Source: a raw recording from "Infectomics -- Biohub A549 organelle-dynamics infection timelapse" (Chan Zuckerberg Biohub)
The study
Live A549 human lung adenocarcinoma cells carrying fluorescent reporters were imaged in 3D over time on Mantis, a combined label-free and light-sheet microscope, under three conditions: uninfected, dengue virus (MOI 5) and Zika virus (MOI 5), with 81 fields each in one well per condition.

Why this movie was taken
It is one of the 81 fields of well B4 (Zika virus, MOI 5), recorded as part of a collection on organelle dynamics during infection; it was not chosen for what it shows and may be uneventful. Left panel: fluorescence, green = CAAX-mScarlet (plasma membrane), magenta = H2B-IFP (nucleus). Right panel: label-free phase of the same field, one plane. No channel reports which cells are infected. There are 11 frames, 120 min apart, from 5 h to 25 h after infection (taking the archive's 'hours post perturbation' as the first frame); 0.260 µm per pixel. Fluorescence is a projection that may not span the cells' whole depth, reduced in size, at fixed contrast with gamma 0.7; the brightest parts can saturate. Bleaching, drift and focus were not corrected. Fields of one well can overlap, so they are not independent replicates.

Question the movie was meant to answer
Do the shape, membrane, nuclei, division or number of these cells change between 5 and 25 h after Zika virus was added, and if so, how and when?

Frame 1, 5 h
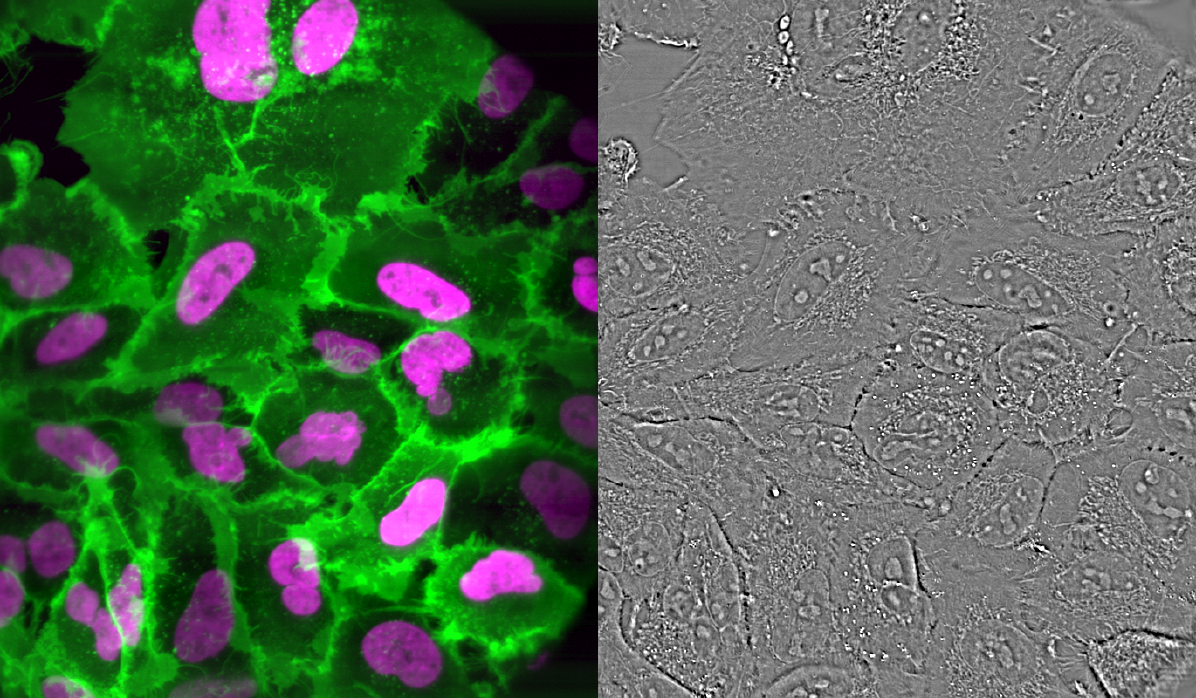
These A549 cells form a nearly closed epithelial sheet, spread flat and pressed together at their borders. CAAX-mScarlet, lipid-anchored to the inner face of the plasma membrane, is strongest where neighbours meet, overlap or fold their edges, and fine protrusions fringe many borders. Its puncta beside the nuclei of the very large cell at the top, which appears to hold at least two nuclei, are probably endosomal or Golgi membrane. H2B-IFP marks chromatin; its uneven brightness between cells more likely reflects reporter expression than infection.

Zika virus enters by endocytosis, and its RNA is translated and copied on remodelled ER membranes. In other work the first progeny appear roughly half a day to a day after entry, and later effects can include vacuolation, rounding and death. At MOI 5 most cells should have met virus, but nothing here identifies infected ones.

At 5 h the sheet looks intact: cells are adherent, nucleoli are distinct in phase, and granules and filaments, probably including mitochondria and lipid droplets, surround the nuclei. No clear mitotic figure is visible. Several nuclei are already lobed, budded or accompanied by smaller bodies, probably from earlier division errors in this aneuploid line, so they form the baseline for judging later nuclear change.

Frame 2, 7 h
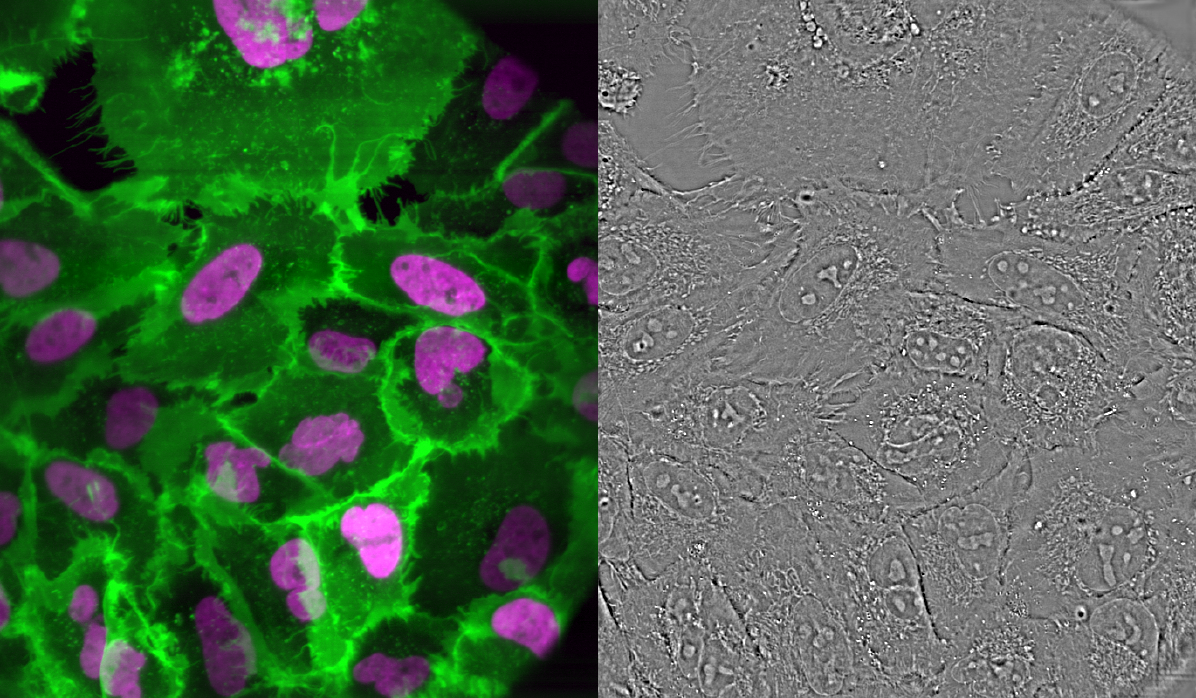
The sheet is rearranging by crawling and by pulling at its contacts, with no sign of cell death. The very large cell has shifted upward, carrying its nuclei with it. Its left margin has drawn back, leaving thin fibres across the bare substrate, and gaps have opened along its lower border, where bundled strands still reach its neighbours. These look like retraction fibres, formed when actomyosin pulls an edge back faster than its adhesions release. Uninfected A549 cells also do this, so it cannot be assigned to Zika.

Neighbours' membranes now lie over more of some nuclei, consistent with lamellae sliding over adjacent cells. One bright, previously smooth nucleus has moved, turned and become notched, probably bent by cytoskeletal force as the cell crawls. The dim band across it coincides with an elongated nucleolus in phase, which is poor in H2B, so it is neither a fold nor a sign of condensing chromosomes. The lobed and budded nuclei persist, supporting their use as baseline. Nucleoli remain distinct, and I see no mitosis, rounding or obvious vacuolation, which is unsurprising this early in infection.

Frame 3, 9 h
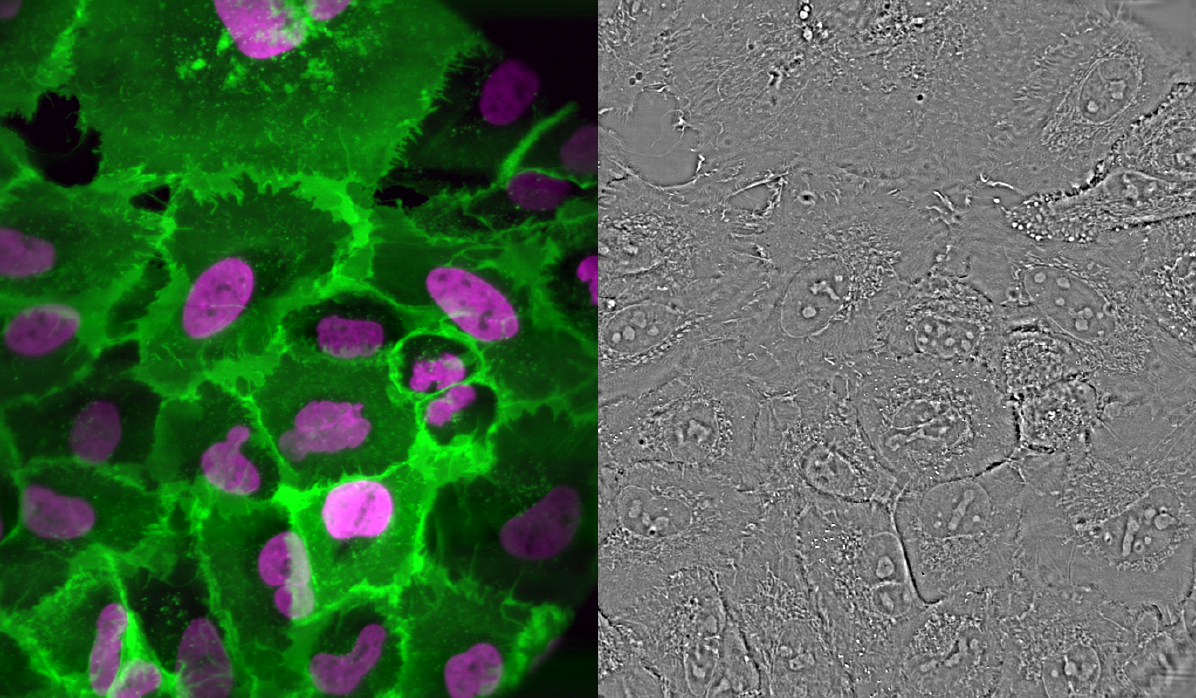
One cell has divided since 7 h, the first division seen here. The round-margined cell with a lobed nucleus and a small satellite body has been replaced by two compact daughters, with CAAX-marked membrane running between them. Because its nucleoli were still visible at 7 h, it probably entered mitosis, separated its chromosomes and divided its cytoplasm within this interval, so the mitosis itself was missed. Both daughter nuclei are small and lobed, consistent with nuclear envelopes still reforming, or with uneven chromosome segregation in a cell that was already abnormal. This cell could still divide, but its infection status is unknown.

The sheet is closing its gaps only in part. The bare patch beside the very large cell's left margin has shrunk by about a third and most of the retraction fibres there are gone, as expected when lamellae re-advance over withdrawn ground. Gaps along its lower border persist, so contraction and spreading are still competing at that edge. The notched nucleus has rounded up again around its long nucleolus, showing that the indentation was elastic and needed no lasting change in the nucleus. No death or obvious vacuolation is visible.

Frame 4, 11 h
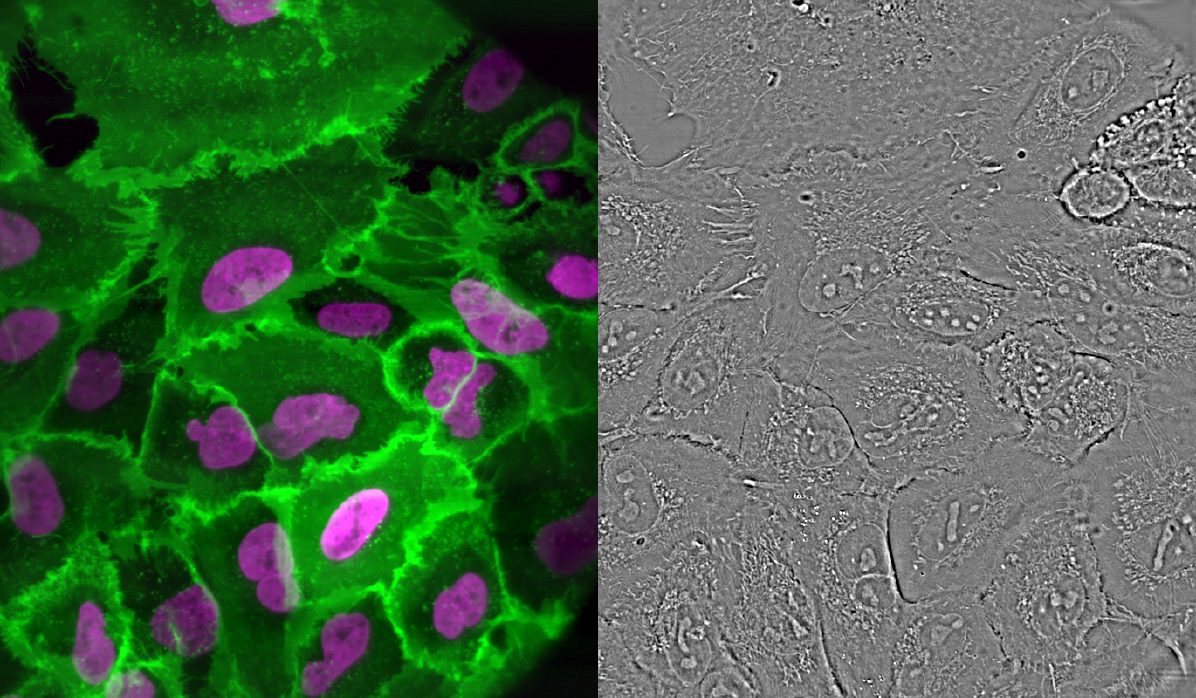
The two daughters have left mitosis and are returning to interphase. Their nuclei have enlarged as chromatin decondenses, nucleoli are visible in phase, and both cells have spread while staying pressed together along a continuous CAAX-marked border. CAAX puncta beside the nuclei are probably recovering endosomal or Golgi membrane. Both nuclei remain strongly lobed two hours on. Slow reshaping after mitosis, uneven segregation, irregularity inherited from the mother or squeezing between two tightly packed sisters could each explain this, and one frame cannot separate them.

A second division probably occurred near the upper right edge: where one spread cell had a single nucleus, two small rounded cells now sit side by side, each with a compact nucleus and its own membrane rim. Mitosis was missed, and the dim edge makes shrinkage of dying cells hard to exclude.

Elsewhere, cells keep pulling on and crawling over one another. A border near the centre has drawn into long strands, probably retraction fibres, and the very large cell's nuclei have moved farther out of view. I see no widespread rounding or vacuolation that would suggest viral damage.

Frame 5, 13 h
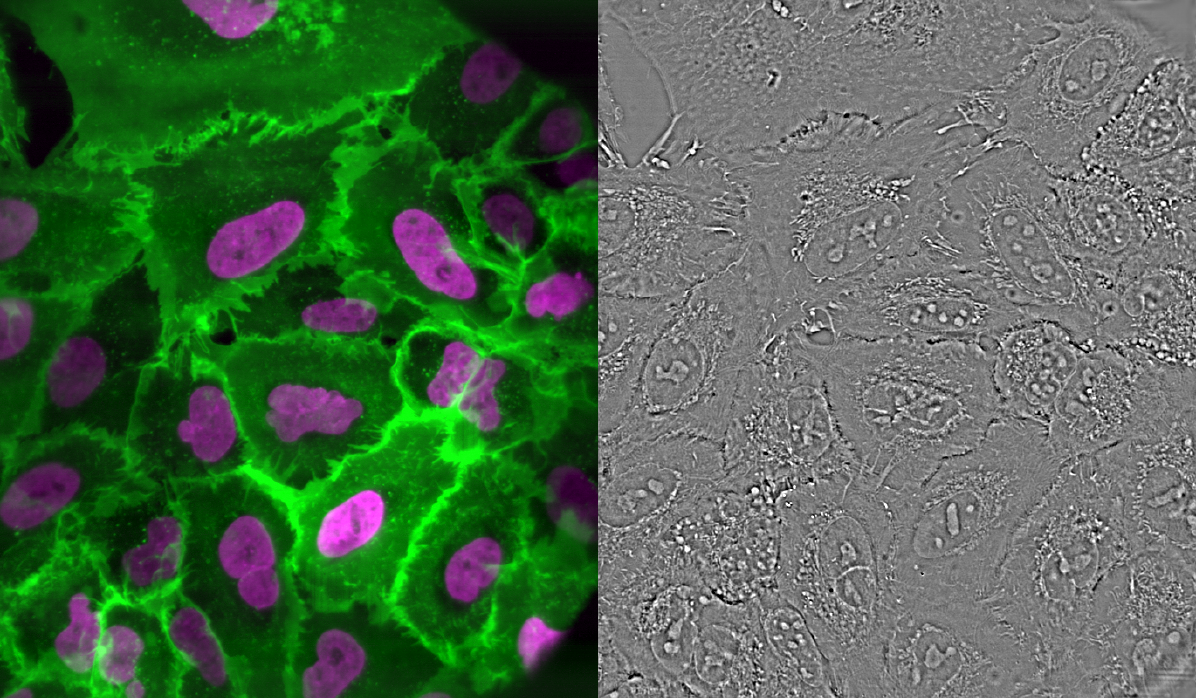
The two small rounded cells near the upper right edge have flattened back into the sheet. Their nuclei are larger, and phase shows nucleoli in at least one, so division, not dying shrinkage, now best explains them. The first pair of daughters stays pressed together with perinuclear CAAX puncta, and both nuclei remain strongly lobed four hours on. Full spreading has not yet relaxed them, so compression between the sisters, slow reshaping or an inherited irregularity all stay possible.

Migration dominates the interval. The cell below the long strands has crawled up and inward, carrying its nucleus with it, and the strands have gone, as expected if retraction fibres released or were covered. The strongly CAAX-labelled cell has pulled part of its edge into a dense knot, probably folded or overlapping membrane.

At lower left, one more nucleus is visible, from immigration or a missed division. A nearby cell looks packed with refractile granules, and its nucleus is bent; the granules could be lipid droplets, endosomes or early vacuoles, and cannot be assigned to Zika. I see no clear death.

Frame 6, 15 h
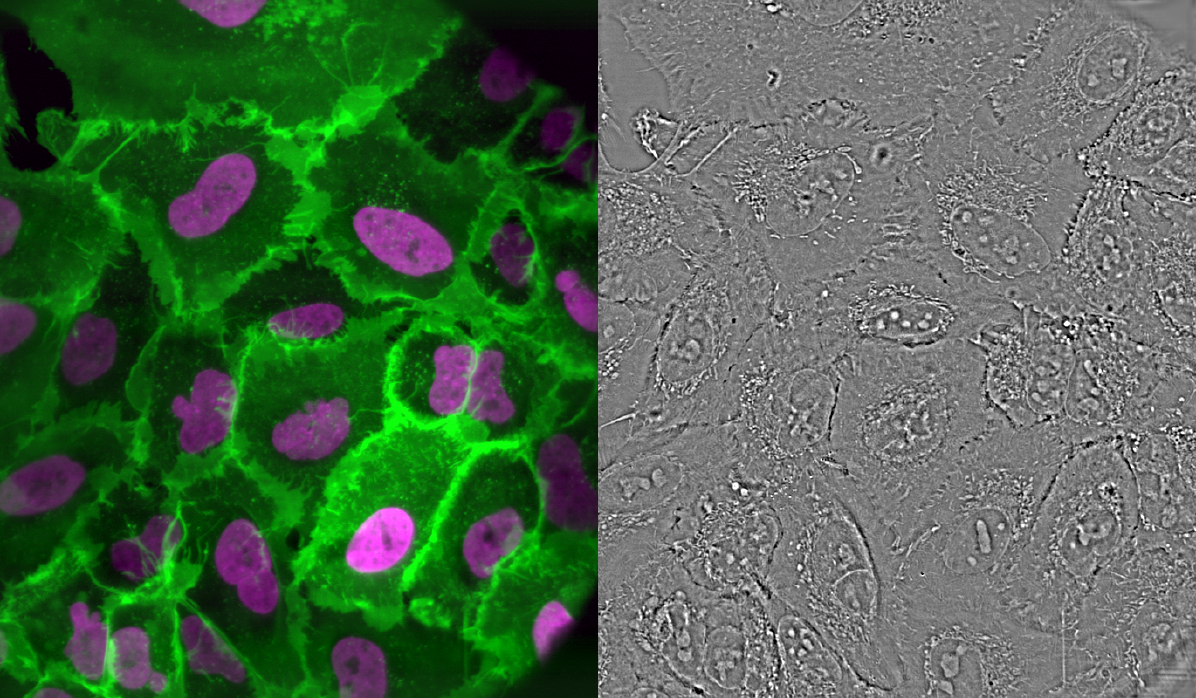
Crawling and contact remodelling continue, with no clear new division or death. Neighbouring cells have spread over the two small gaps flanking the elongated cell near the centre. The cell below now lays a fringed lamella over that cell's nucleus.

The cell above and to the right has turned its nucleus and shed the neighbour's membrane that overlapped it. CAAX puncta and phase-dense granules now gather on one side of this nucleus, probably endosomes, Golgi and mitochondria repositioning with it. The strongly labelled cell has partly spread out its knot, supporting folded membrane that can be redeployed.

Two already irregular nuclei have changed shape: one is more compact and notched, the other has a more prominent bud. Cytoskeletal force on a weak lamina could do this, and it need not be viral. The first daughters remain lobed and paired.

The granule-packed cell at lower left now looks flatter and less refractile, weakening the early-vacuole reading, although focus may contribute. Nothing here yet marks Zika damage.

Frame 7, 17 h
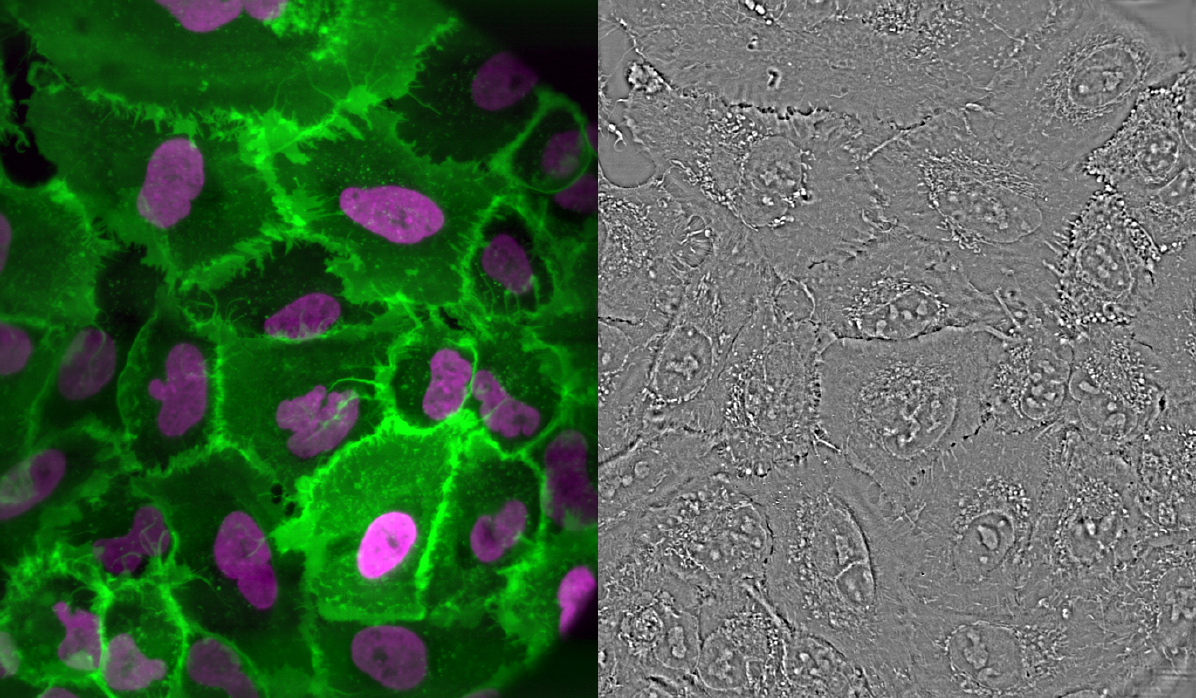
The sheet is still remodelling its contacts, with no clear new division or death. The very large cell has shifted so that two nuclei or nuclear lobes are now in view, and membrane has spread over part of the bare gap at its left. In the first pair of daughters, both nuclei have turned and their centres lie about 15 µm apart, yet they still abut across the shared border. The sisters are reorienting inside their own cells and have not crawled apart.

The lobed nucleus in the central cell has changed most, with deeper clefts than at 15 h. CAAX-marked strands now run from the daughters' border across it, probably neighbouring protrusions or membrane folds lying over or in a groove. Local cytoskeletal force on an already irregular nucleus could deepen the clefts, though a projection cannot show whether the strands indent it. To its left, the other budded nucleus has elongated and lost most of its overlying membrane as the border straightened, but keeps its bud.

At lower left, the nucleus of the formerly granule-packed cell has bent into a V, and a rounded granular cluster about 10 µm across now sits beside a neighbour's irregular nucleus. Zika can build ER-derived compartments next to the nucleus [PMC13517270], but organelles gathered at the cell centre could look the same. Nucleoli stay distinct, so this is no clear sign of viral damage at 17 h.

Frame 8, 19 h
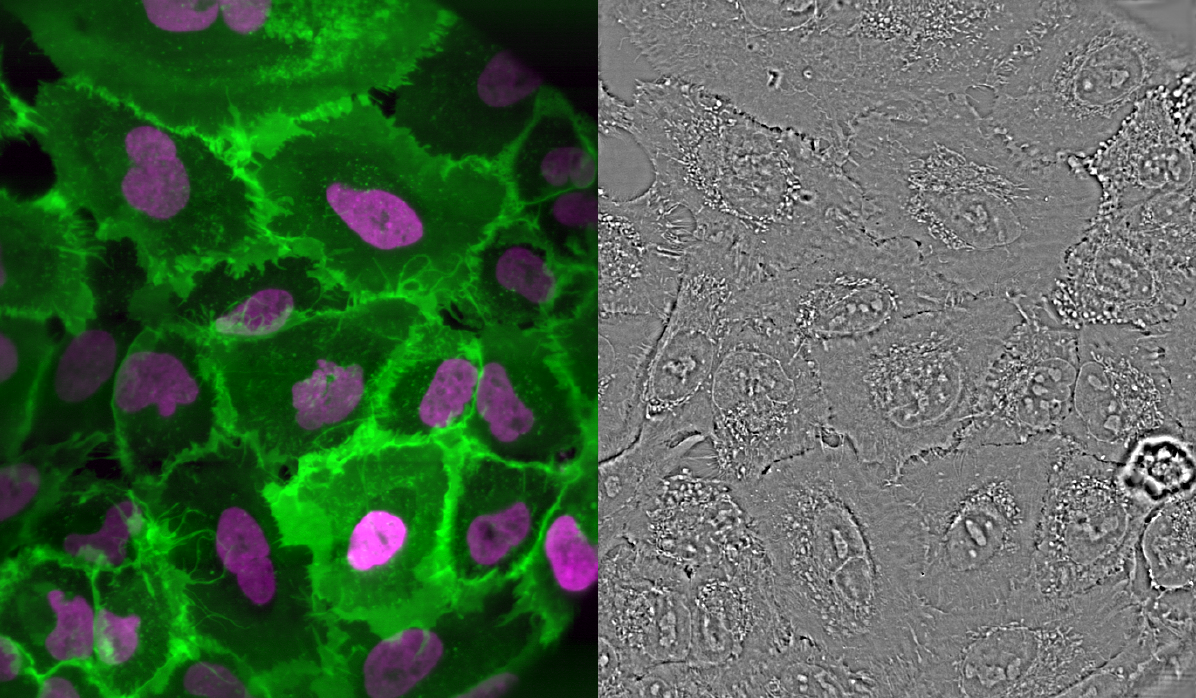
One cell has probably died and been squeezed out of the sheet, the first likely death here. At the right margin, a compact, refractile, coarse-textured body no wider than a spread nucleus now sits where a dim nucleus lay at 17 h, and that nucleus is gone from view. Neighbours' CAAX-marked borders converge beneath it around a small dark gap holding faint scraps of signal, as expected when epithelial cells close under an extruding one. Mitotic rounding is less likely at this size, but the nucleus may have migrated away and floating debris landed there. One death cannot be assigned to Zika.

The central nucleus has lost most of its overlying strands but is still about as cleft as at 17 h, so membrane lying over it is not needed to hold the clefts open. Both first daughters' nuclei are now smoother while they still abut, ten or more hours after division. That fits slow reshaping of a compliant nucleus more than fixed damage from the division. Elsewhere the sheet keeps crawling, without general rounding.

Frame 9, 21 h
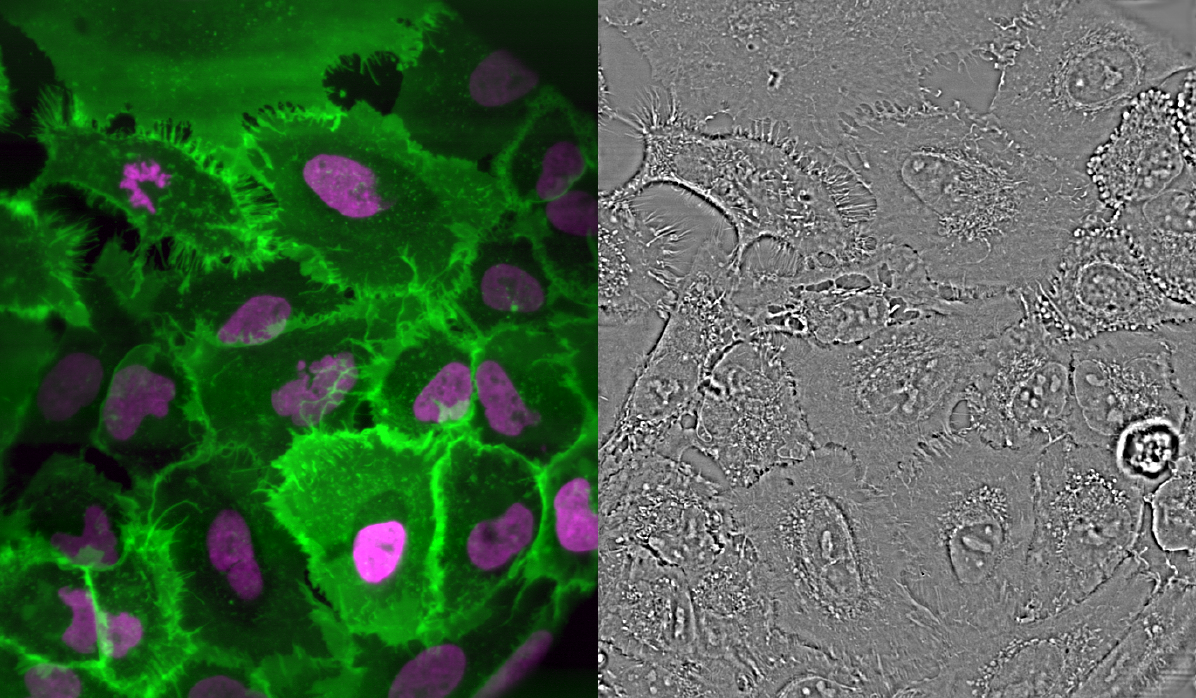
The cell at upper left has entered mitosis, the first caught in the act here. Its smooth, bilobed nucleus has condensed into a compact, jagged open ring of chromosomes, and phase no longer shows nucleoli or a nuclear outline. This fits prometaphase, with chromosomes probably arranged around a forming spindle; apoptotic condensation would more likely give smooth clumps and blebbing. Its margins are withdrawing, leaving combs of retraction fibres and opening bare gaps, as expected in early mitotic rounding when adhesions shrink and cortical tension rises. Coarser CAAX puncta across the cytoplasm suggest dispersed endomembranes. This cell can still enter mitosis at 21 h, though its infection status is unknown.

The elongated cell just below it has gained smooth, clear pockets around its nucleus, absent at 19 h. CAAX signal continues across them at cytoplasmic level, unlike bare substrate, so they are not open holes in the sheet. They could be large vacuoles, which Zika can induce [PMC7508361], or fluid-filled spaces under an overlapping neighbour.

The central nucleus is more deeply cleft as strands return across it, but it was already cleft without them. The refractile body at the right has shifted and rounded up, consistent with a dead cell resting on the sheet. Elsewhere, cells remain spread.

